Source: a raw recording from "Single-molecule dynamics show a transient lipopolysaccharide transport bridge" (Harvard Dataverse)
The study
The authors image single dye-labelled subunits of the LPS transport machine (LptA, B, C, D or E), which carries LPS from the inner to the outer membrane, in bacteria (inferred to be live Escherichia coli), and compare conditions including induction of extra or altered LptC.

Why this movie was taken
It is one of several recordings made for tracking LptB with and without extra wild-type LptC; this is an uninduced control (no arabinose). Yellow to white: labelled LptB, the cytoplasmic ATPase of the inner-membrane complex (tag and dye unknown). Blue: cell bodies from one inverted phase-contrast still taken about 21 s earlier and repeated in every frame, so it cannot show change and may be offset. TIRF lights only the cell side next to the coverslip. 150 frames, 0.10 s apart, 0-15.2 s of a 51 s recording; no stimulus. Crop 30.7 µm wide, 0.080 µm per pixel, lightly smoothed, static background subtracted, fixed contrast with the brightest objects saturated; no bleach or drift correction. Spots may vanish by bleaching, blinking or leaving the lit zone; some may be dye on the glass.

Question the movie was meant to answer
Where do LptB spots appear, and do they move or stay in place, when extra LptC is not induced?

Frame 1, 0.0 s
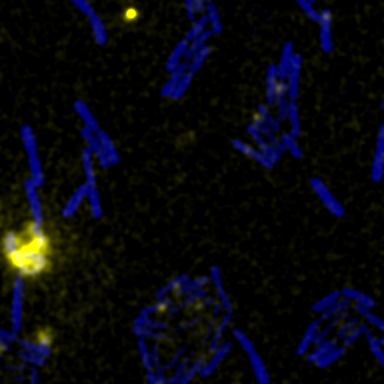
The cells, probably live E. coli, sit as single rods, end-to-end pairs and small packed microcolonies, and each must keep moving newly made LPS out to its surface. From other work, an LptB dimer on the cytoplasmic face of the inner membrane burns ATP to drive LptF and LptG, which extract LPS. LPS then passes through LptC and along an LptA bridge to LptD/E in the outer membrane. An LptB engaged in a complete bridge should therefore be tethered and nearly still, one in an unbridged inner-membrane complex should wander in the membrane, and free cytoplasmic LptB should mostly move too fast to form a spot. Here LptC is at its uninduced level, giving the baseline for that comparison.

At this moment only a few faint LptB spots lie on cells, mainly within the microcolonies, while most rods show none; sparse labelling and the thin lit zone mean this does not count their LptB. The saturated mass over short, rounded bodies is far too bright for single molecules and is probably a damaged, dye-loaded cell cluster or an aggregate. The compact bright spot away from any cell is probably on the glass. Whether the cell-associated LptB is tethered or diffusing cannot be read from one frame.

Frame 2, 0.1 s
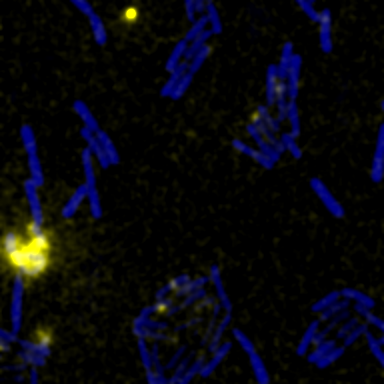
Over this 0.1 s step at least three LptB spots stay close to where they were: one in the large lower colony, now brighter, and two in the upper-right colony. That fits LptB held in an inner-membrane complex rather than free in the cytoplasm, where it would blur out. It does not yet show tethering to an outer-membrane bridge. An unbridged complex diffusing at about 0.1 µm²/s, a plausible inner-membrane value, would typically move about 0.2 µm per frame, and a single step can be much shorter by chance. A fourth LptB, at the margin of the lower colony, shifts about 0.25 µm, as such a complex might; fainter signals nearby could be diffusion, blinking or noise.

The overly bright mass keeps its outline, and only the brightness inside it fluctuates. It is probably dye trapped in or around damaged cells, and says little about LptB in working complexes.

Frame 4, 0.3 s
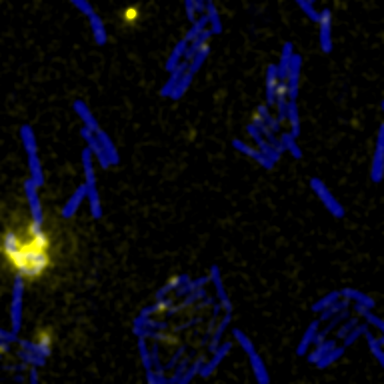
Two behaviours appear among the LptB molecules within 0.3 s. In the large lower colony one LptB stays within about 0.1 µm, whereas its neighbour at the colony margin travels about 0.5 µm in steady steps. A complex diffusing at about 0.1 µm²/s would typically move 0.3-0.4 µm in that time, so the neighbour fits an unbridged inner-membrane complex and the still one becomes a candidate for tethering, although a slow or confined molecule fits too.

A faint LptB at the edge of the upper-middle colony also moves, about 0.45 µm in 0.2 s. In the upper-right colony, one LptB holds within about 0.2 µm, a second shifts about 0.25 µm as it sharpens, and a third becomes clearer beside it, probably through dye blinking or entry into the lit zone, not new assembly.

The bright mass keeps its outline while its interior flickers.

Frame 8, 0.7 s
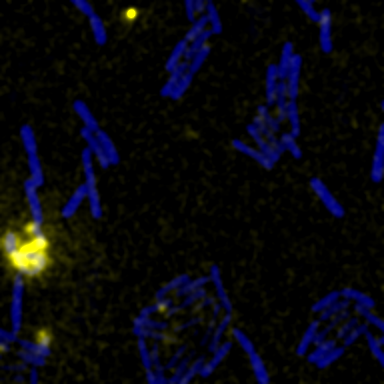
The few visible LptB molecules now separate by how long they last and how far they go. In the large lower colony, one LptB holds its position to within about 0.1 µm through 0.7 s, whereas its moving neighbour is gone by 0.4 s. A complex diffusing freely at about 0.1 µm²/s would typically wander about 0.4 µm in these 0.4 s, so the survivor is probably confined or tethered, as in a complete bridge. A faint spot at a cell end near the upper-right edge also stays put. Yet a similarly faint spot away from any cell persists too, so dye on the glass beneath a cell remains an alternative.

In the upper-right colony, the main LptB shifts about 0.3 µm at 0.4 s, dims and is lost. Its neighbour drifts about 0.5 µm by 0.6 s before fading. Both fit mobile complexes, and bleaching, blinking or escape from the lit zone could end them; neither shows bridge disassembly.

The bright mass brightens in one lobe beside the adjoining rod, a fluctuation within a fixed outline.

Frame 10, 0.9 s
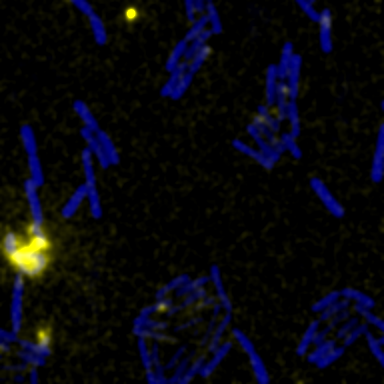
The longest-lasting LptB spot, in the large lower colony, is still in place at 0.9 s. A complex diffusing freely at about 0.1 µm²/s would typically have wandered about 0.6 µm since the start, so confinement or tethering gains support, although one spot cannot distinguish a complete bridge from another anchor. The spot on the rod near the upper-right edge also stays put. The faint off-cell spot fades by 0.9 s, but its loss does not rule out dye on the glass beneath cells.

At the edge of the upper-middle colony, an LptB spot becomes clear at 0.8 s and dims at 0.9 s with little displacement. In the upper-right colony, another becomes distinct at 0.9 s. These could be newly visible molecules or earlier ones returning from a dark state; one or two frames cannot show whether either is tethered.

The lobe beside the rod at the bright mass falls back to its earlier brightness, so its flare was a fluctuation of dye already there.

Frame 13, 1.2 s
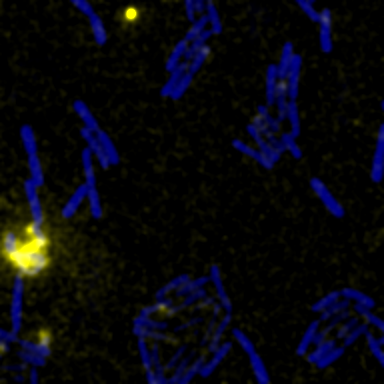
LptB now shows both staying and wandering behaviour. The anchored candidate in the large lower colony holds its place through 1.2 s, though dimmer at the end, whereas a free complex at about 0.1 µm²/s would typically have travelled about 0.7 µm. The LptB spot on the rod near the upper-right edge also stays. At the edge of the upper-middle colony, LptB fades at 1.0 s, returns at 1.1 s and dims again in nearly the same place. That is more like one molecule fluctuating in brightness than repeated arrivals.

In the upper-right colony, LptB holds until 1.0 s, then appears about 0.4 µm along the cell at 1.1 s and remains near there. An unbridged complex could diffuse that far, but one molecule going dark as a neighbour lights up is equally possible.

The lobe beside the bright mass flares again, so dye there persists and flickers.

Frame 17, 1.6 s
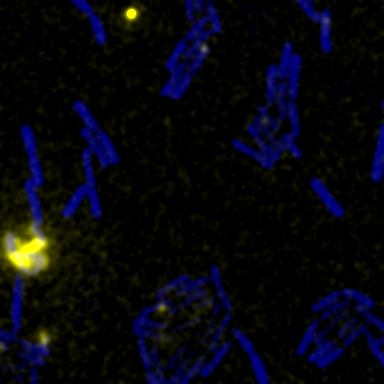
The anchored LptB in the large lower colony becomes more convincing because a second LptB now shows what motion looks like. The anchored molecule brightens at 1.3-1.4 s and then dims without leaving its place, now held to within about 0.05 µm for 1.6 s, when free diffusion at about 0.1 µm²/s would typically carry it 0.8 µm. LptB at the edge of the upper-middle colony sharpens from 1.3 s but moves about 0.3 µm between 1.2 and 1.6 s, in frame-to-frame steps several times larger than the anchored molecule's. It is therefore more likely an inner-membrane complex drifting slowly than one pinned by a bridge. The fainter LptB on the rod near the upper-right edge stays within about 0.2 µm.

In the upper-right colony, the LptB that appeared displaced at 1.1 s is lost by 1.3 s, so whether it diffused remains unresolved. A weak spot is visible lower in that colony at 1.5-1.6 s, too far away to be confidently linked to it.

The lobe beside the bright mass dims over 0.4 s, another of its fluctuations.

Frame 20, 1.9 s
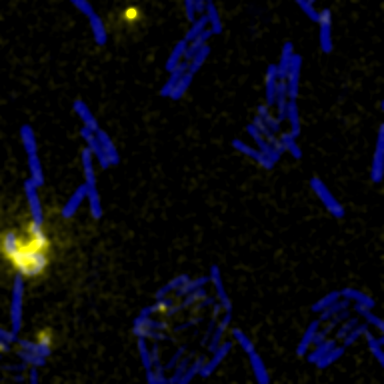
The anchored and the drifting LptB continue to differ. LptB in the large lower colony remains fixed and is compact at 1.9 s, when free diffusion at about 0.1 µm²/s would typically have carried it nearly 0.9 µm. That again favours a stable anchor, possibly a complete bridge. LptB on the rod near the upper-right edge also persists.

At the edge of the upper-middle colony, LptB shifts a further 0.2 µm at 1.7 s as it dims, and is almost lost at 1.8 s. Because it was already moving, its loss says nothing about a bridge letting go; bleaching, blinking or movement up the cell's curve out of the lit zone could all end the track. The weak spot in the upper-right colony is also lost.

A broad, elongated signal at the edge of the lower-left cluster dims but stays, extending beyond the cells; it is probably several molecules or debris, not one LptB.

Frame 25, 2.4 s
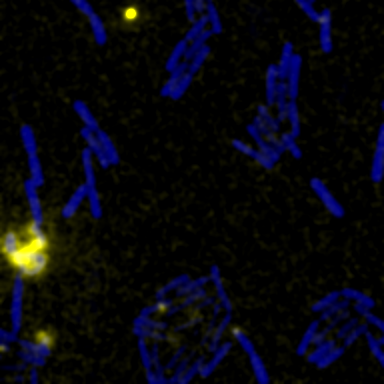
A second LptB now appears at the tip of the rod beside the large lower colony, and it is not held like the anchored one. It is faint at 2.0 s and by 2.3-2.4 s has shifted about 0.35 µm, close to the 0.4 µm that free diffusion at about 0.1 µm²/s would typically give, and a curved pole foreshortens movement further. An unbridged inner-membrane complex exploring the cell end fits this better than a bridge or dye stuck to the glass. Its appearance probably reflects dye recovery or entry into the lit zone.

The anchored LptB in the large lower colony still holds its place, when a free complex would typically have travelled about 1 µm. LptB on the rod near the upper-right edge nearly vanishes at 2.2-2.3 s and faintly returns at 2.4 s, about 0.2 µm away, so blinking near a retained site is likely. In the upper-right colony, LptB shows at one edge only at about 2.0-2.1 s, too briefly to judge its motion.

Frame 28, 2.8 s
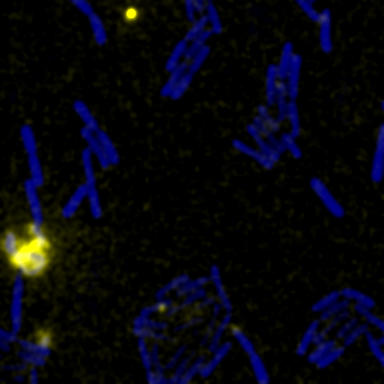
The longest-watched LptB, in the large lower colony, is still held in place and stays compact through 2.8 s, when a free complex at about 0.1 µm²/s would typically have wandered about 1.1 µm. From other work, outer-membrane proteins lack long-range diffusion because LPS and neighbouring proteins lock them into networks that include LptD [PMC9629720]. A complete bridge would therefore pin LptB in just this way, although dye on the glass beneath the cell could look the same.

LptB at the rod pole dims from 2.5 s and drifts about 0.2 µm toward the extreme tip. It keeps moving by more than the few hundredths of a micrometre seen for the anchored molecule, so it still looks mobile. LptB on the rod near the upper-right edge strengthens at 2.7 s and fades again near the same site. In the upper-right colony, a faint LptB spot appears at 2.8 s, too new to classify.

The broad signal by the lower-left cluster dims without leaving.

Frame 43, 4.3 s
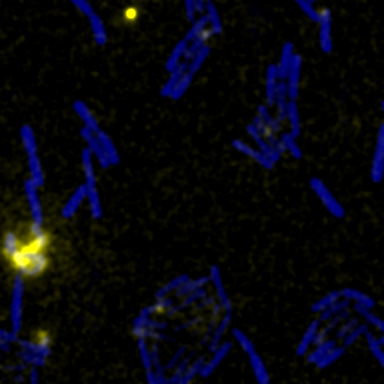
LptB holds in one cell while it moves in several others. The anchored molecule in the large lower colony stays within about 0.03 µm until 4.0 s, then steps about 0.25 µm at 4.1 s and settles again. That step is many times its earlier scatter, so it is a real displacement: a tether that slipped or re-formed nearby, or a second molecule taking over.

In the upper-right colony, LptB in the lower half emerges at 3.3 s and roams over about 0.5 µm by 4.3 s, and its upper neighbour travels about 0.5 µm between 3.2 and 3.5 s before it is lost. LptB at the rod pole brightens as it drifts 0.5-0.6 µm, and fades by 3.9 s. All three spread at roughly 0.05-0.1 µm²/s, as unbridged inner-membrane complexes might.

LptB on the rod near the upper-right edge shifts 0.3-0.4 µm before fading at 3.2 s, and a signal 0.5 µm away follows from 4.1 s. In the upper-middle colony, LptB appears at 4.0 s and is moving, by up to 0.3 µm per frame.

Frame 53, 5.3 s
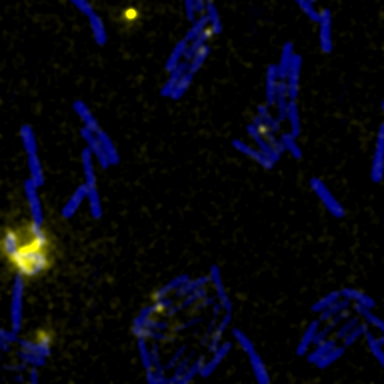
LptB in the upper-middle colony is caught stopping. It wanders until 4.3 s, steps about 0.3 µm at 4.4 s and settles by 4.6 s at one point, where it then stays within about 0.03 µm to 5.3 s. A diffusing inner-membrane complex captured by an immobile partner would do this, as expected if a bridge to LptD/E is completed; the frames show the arrest, not the partner. Dye stuck on the glass would not have arrived by moving.

In the upper-right colony, LptB returns at 5.0 s, moves about 0.3 µm and is also nearly still at 5.2-5.3 s, too recently to classify.

In the large lower colony, the long-followed LptB dims, is dark near 5.0-5.1 s and is back in place at 5.3 s, as a blinking dye on a tethered complex would be. Another LptB, about 0.8 µm away, shows on and off from 4.4 s and is visible at the same time, so one complex is not hopping. At the far end of the upper-middle colony, LptB travels about 0.5 µm along the cell between 4.6 and 5.1 s.

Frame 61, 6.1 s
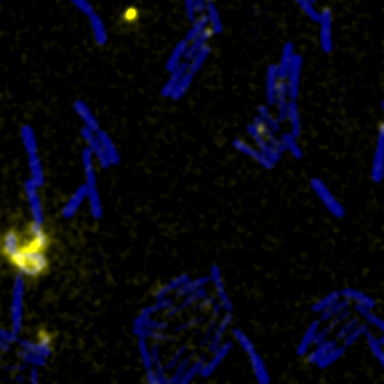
LptB is now arrested in two colonies. In the upper-middle colony it stays within about 0.03 µm at undiminished brightness. In the upper-right colony, LptB that moved at 5.0-5.1 s keeps within about 0.05 µm until 6.0 s, where free diffusion at 0.1 µm²/s would typically give 0.5-0.6 µm, then shifts about 0.15 µm at 6.1 s. Its earlier approach was real movement, so this is probably a second mobile complex that was captured, though perhaps less firmly.

In the large lower colony, the two LptB molecules part ways. The long-held one is last seen at 5.4 s and disappears without visible travel, as bleaching or a dark state would produce. Its neighbour at the colony margin is bright to 5.8 s, shifts by about 0.2-0.3 µm from frame to frame and then dims while moving outward, so it behaves as a mobile complex.

At the far end of the upper-middle colony, LptB reappears from 5.5 s, about 0.2 µm beyond its last place, brightens at 5.7 s and is gone by 6.0 s, consistent with one molecule drifting along the cell.

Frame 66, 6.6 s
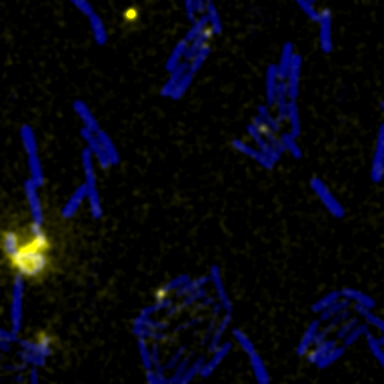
Held and mobile LptB are now both in view. In the upper-middle colony LptB remains within about 0.03 µm. In the upper-right colony it shifts about 0.3 µm at 6.2 s and settles back near its earlier place, so its confinement is looser. Free diffusion at 0.1 µm²/s would typically give about 0.45 µm in 0.5 s. A complete bridge would explain the first well; the second could be on a slack or brief attachment.

Near the outer edge of the lower-right colony, LptB visible by 6.2 s travels about 0.4 µm by 6.6 s, mostly along one direction, as a complex free in the inner membrane would.

At the margin of the large lower colony, LptB that was faint at 6.2-6.4 s becomes bright at 6.5-6.6 s while shifting about 0.2-0.3 µm. It continues from where the earlier margin molecule faded, so this is probably the same wandering complex coming back into view. LptB on the rod at the right edge is lost after 6.4 s without visible departure.

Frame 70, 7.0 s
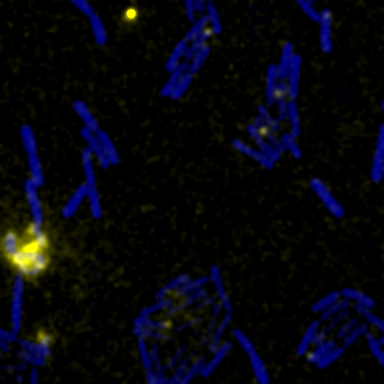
Two LptB molecules wander while two stay local. At the margin of the large lower colony, LptB drifts about 0.35 µm along the edge between 6.6 and 6.9 s, then fades to a faint blur farther along by 7.0 s. Free diffusion at 0.1 µm²/s would typically give about the same distance, so an unbridged inner-membrane complex fits; moving up the cell's curve out of the lit zone may explain the fading.

Near the edge of the lower-right colony, LptB moves on, reverses and covers about 0.3 µm within 0.2 s, so it is also mobile, not confined. A second LptB inside the large colony shows from 6.7 s and shifts about 0.25 µm by 7.0 s, too briefly to classify.

LptB in the upper-middle colony moves less than 0.1 µm, and that in the upper-right colony no more than about 0.2 µm, half the typical free displacement in 0.4 s, so these two remain confined. Another LptB in the upper-right colony, clear only at 7.0 s, cannot yet be classified.

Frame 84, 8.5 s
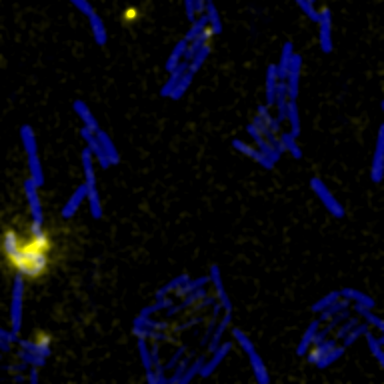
LptB near the edge of the lower-right colony now stops moving. It is still wandering at 7.1 s, dark at 7.2 s, steps about 0.3 µm at 7.3 s, and from 7.4 s stays at one point within about 0.03 µm to 8.5 s, brighter than while it moved. Free diffusion at 0.1 µm²/s would typically have carried it almost 0.7 µm. This is a second clear arrest of a mobile complex, as expected if LptB is captured into a bridge, and LptB in the upper-middle colony holds just as firmly.

Other LptB keeps moving. At the large lower colony's margin, LptB runs back along the edge from 7.1 to 7.5 s and, after a gap of about 0.3 s, is seen at 7.9-8.1 s more than 1 µm from its farthest point, consistent with one wandering complex. In the upper-right colony, the upper LptB travels about 0.8 µm between 7.0 and 8.0 s with only short gaps. The lower one dims near 7.2 s, recovers about 0.2-0.3 µm away by 7.8 s and fades by 8.4 s.

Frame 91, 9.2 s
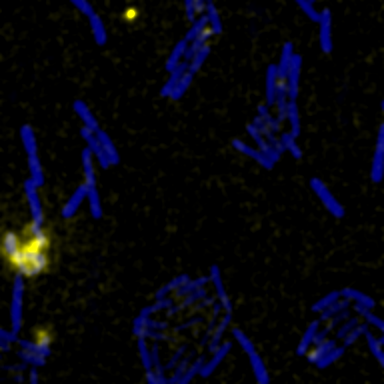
LptB is now held in two colonies at once. In the upper-middle colony it moves only about 0.1 µm over this 0.7 s, when free diffusion at 0.1 µm²/s would typically give 0.5 µm. It has been held there for more than 4 s since it stopped, favouring a durable anchor such as a complete bridge. Near the lower-right colony's edge, LptB keeps within about 0.1 µm, so the molecule that stopped there at 7.4 s also remains pinned.

In the upper-right colony, LptB appears at 8.6 s, stays within about 0.3 µm to 8.9 s and largely fades. LptB then shows briefly at 9.0 s and at 9.2 s, each roughly 1 µm or more from the preceding clear sighting. That is several times the typical free displacement, so different molecules lighting up in turn are likelier than one wandering complex.

The large lower colony shows no clear lasting LptB, so its formerly anchored molecule remains dark, probably bleached.

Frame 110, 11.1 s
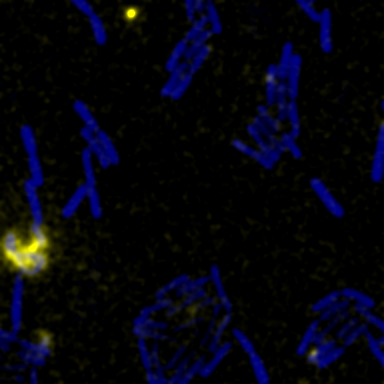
LptB in the upper-middle colony starts to move again after being held for about 4.7 s, while LptB near the lower-right colony's edge stays pinned within about 0.05 µm. The upper-middle molecule shifts about 0.15 µm at 9.3 s and has moved about 0.6 µm by 9.5 s in successive frames. It then lingers there, dimmer, to 10.2 s. Release from an anchor, as when a bridge comes apart, explains this better than bleaching; a new molecule lighting up along the path is possible but less simple.

A second LptB, about 1 µm from the held site, is visible at the same time from 9.4 s. A dim LptB settles beside it from 10.3 s and stays to 11.1 s.

On the rod beside the large lower colony, LptB appears at 9.6 s, roams within about 0.5 µm and is last seen at 10.7 s. It lies about 0.5-1 µm inside the tip positions seen near 2-4 s, so it does not mark one retained site. In the upper-right colony, LptB clear from 10.9 s cannot yet be classified.

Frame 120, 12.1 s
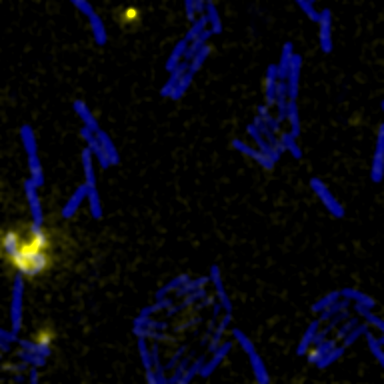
LptB near the lower-right colony's edge remains held while most other cell-associated signals come and go. It moves no more than about 0.1 µm in this second, when free diffusion at 0.1 µm²/s would typically give 0.6 µm, and it has now kept its place since 7.4 s. Its brightness fluctuates without displacement, as dye emission would. A complete bridge remains a good explanation; dye stuck on the glass is unlikely because this molecule arrived by moving. At the edge of the upper-middle colony, a dim LptB has also kept near one place since 10.3 s.

In the upper-right colony, the LptB seen at 11.1 s fades by 11.3 s. Signals at 11.6 and 12.1 s lie about 0.4-0.5 µm from its site, but the dark gaps prevent telling one drifting complex from several molecules. The large lower colony again shows only faint, brief signals.

The signal by the lower-left cluster alternates between broad and compact, fitting several dyes or loose debris. The bright mass keeps a similar outline, again saying little about LptB at work.

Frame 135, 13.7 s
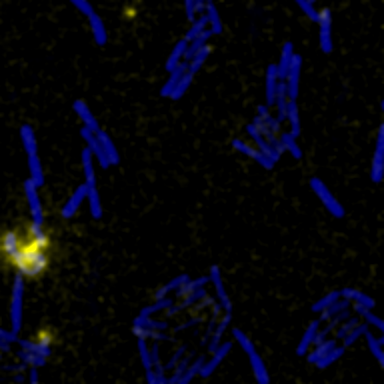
LptB near the lower-right colony's edge leaves the place where it was held for about 4.7 s. It is still there at 12.1 s, has shifted about 0.3 µm at 12.2 s, is about 0.6 µm away by 12.4-12.5 s, and is gone at 12.6 s. Moving, then pinned, then moving again is what reversible capture of an inner-membrane complex should look like, so the hold probably ended by release rather than bleaching. The final loss may be bleaching or escape from the lit zone.

The bright off-cell spot is a useful contrast. It drops sharply between 12.9 and 13.2 s and stays dim in place, as expected when dyes stuck on glass bleach; such dye neither arrives nor departs.

A dim LptB at the edge of the upper-middle colony persists throughout. On the rod near the upper-right edge, LptB clear from 13.5 s shifts up to about 0.4 µm by 13.7 s, too briefly to classify. In the upper-right colony, LptB flickers within about 0.3 µm between 12.1 and 13.2 s, with gaps.

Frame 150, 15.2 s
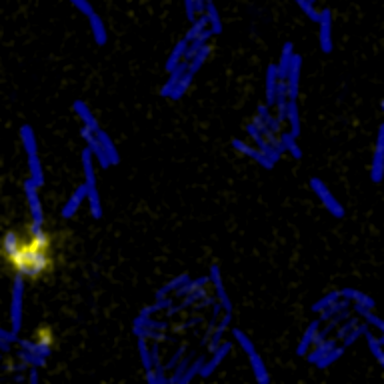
LptB still shows both a held and a moving molecule at the end. At the edge of the upper-middle colony, a dim LptB keeps its place throughout, within about 0.1 µm, and is still faintly present at 15.2 s; it has been there since 10.3 s. Tethering in a bridge fits, but at under half the brightness of the other held molecules it could also be stuck dye. In the large lower colony, LptB appears at 14.7 s and moves about 0.5 µm by 15.1 s, as an unbridged complex might. LptB on the rod near the upper-right edge flickers and fades.

The off-cell spot drops again between 13.9 and 14.0 s and is essentially gone by 15.2 s without moving, as when several dyes on glass bleach in turn.

So without induced LptC, LptB is sparse and switches between wandering and being held. Two molecules arrived, stopped for nearly 5 s and moved off. With so few tracks this movie cannot give the bridged fraction.

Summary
LptB is the cytoplasmic ATPase of the inner-membrane complex. From other work, its ATP use drives LptF and LptG to extract LPS, which passes through LptC and LptA to LptD/E. A completed bridge should pin LptB, because outer-membrane proteins lack long-range diffusion [PMC9629720], whereas an unbridged complex should diffuse.

In these uninduced cells only a few LptB molecules are visible at once, mostly in microcolonies. Two of them wander, stop and move again. In the upper-middle colony LptB moves from 4.0 s, is held from about 4.5 to 9.2 s and then travels about 0.6 µm. Near the lower-right colony's edge LptB moves from 6.2 s, is held from 7.4 to 12.1 s and then travels about 0.6 µm before it is lost. While held they scatter by only about 0.03 µm, whereas free diffusion at 0.1 µm²/s would typically give over 1 µm. A third, in the large lower colony, is held equally tightly from 0 to 4.0 s, steps 0.25 µm and is last seen at 5.4 s, lost without visible travel. Other LptB moves throughout. At the large lower colony's margin, what is probably one LptB ranges over more than 1 µm between 4.4 and 8.1 s, spreading at about 0.15 µm²/s. By 15.2 s few cell-associated signals remain.

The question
The movie answers this partly. Without induced LptC, LptB appears sparsely on cells, at colony edges and interiors and near a pole, and it both stays and moves, with single molecules switching between the two. The frames at 4.3, 5.3 and 8.5 s show one stopping and holding in the upper-middle colony; those at 6.6, 8.5 and 12.1 s show the other moving and then held. Reversible capture into a bridge fits, but no frame shows LptA, LptC or LptD, and links across dim frames are not certain. Long, still tracks are easiest to follow, so held time is over-represented. This control alone cannot show what extra LptC does.

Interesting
1. Two LptB molecules arrive, are held for about 4.7 s and leave. This probably shows bridges, or another anchor, forming and coming apart within seconds; I am moderately confident. Stuck dye does not explain it, since the off-cell spot never moves while it bleaches. Co-imaging labelled LptD, or removing LptA, which should abolish the holds, would test it.

2. The hold times are not simply dye lifetimes. Two holds end with the molecule still visible and moving, and in another uninduced recording some spots stay lit for all 15 s. LPS binding is reported to stabilise the bridge and extend its lifetime [PMC12498426], so changing LPS supply should change the holds. Two complete holds are too few to give a lifetime.

3. LptB near the tip of one rod, at 2.0-3.9 s and 9.6-10.7 s, roams rather than holding. In other work LPS transport is absent from old poles although LptD is present there, so bridge formation seems to be the controlled step [PMC11898776]. Mobile LptB at a tip would fit, but one rod with a pole of unknown age gives low confidence; mapping holds against cell position would test it.

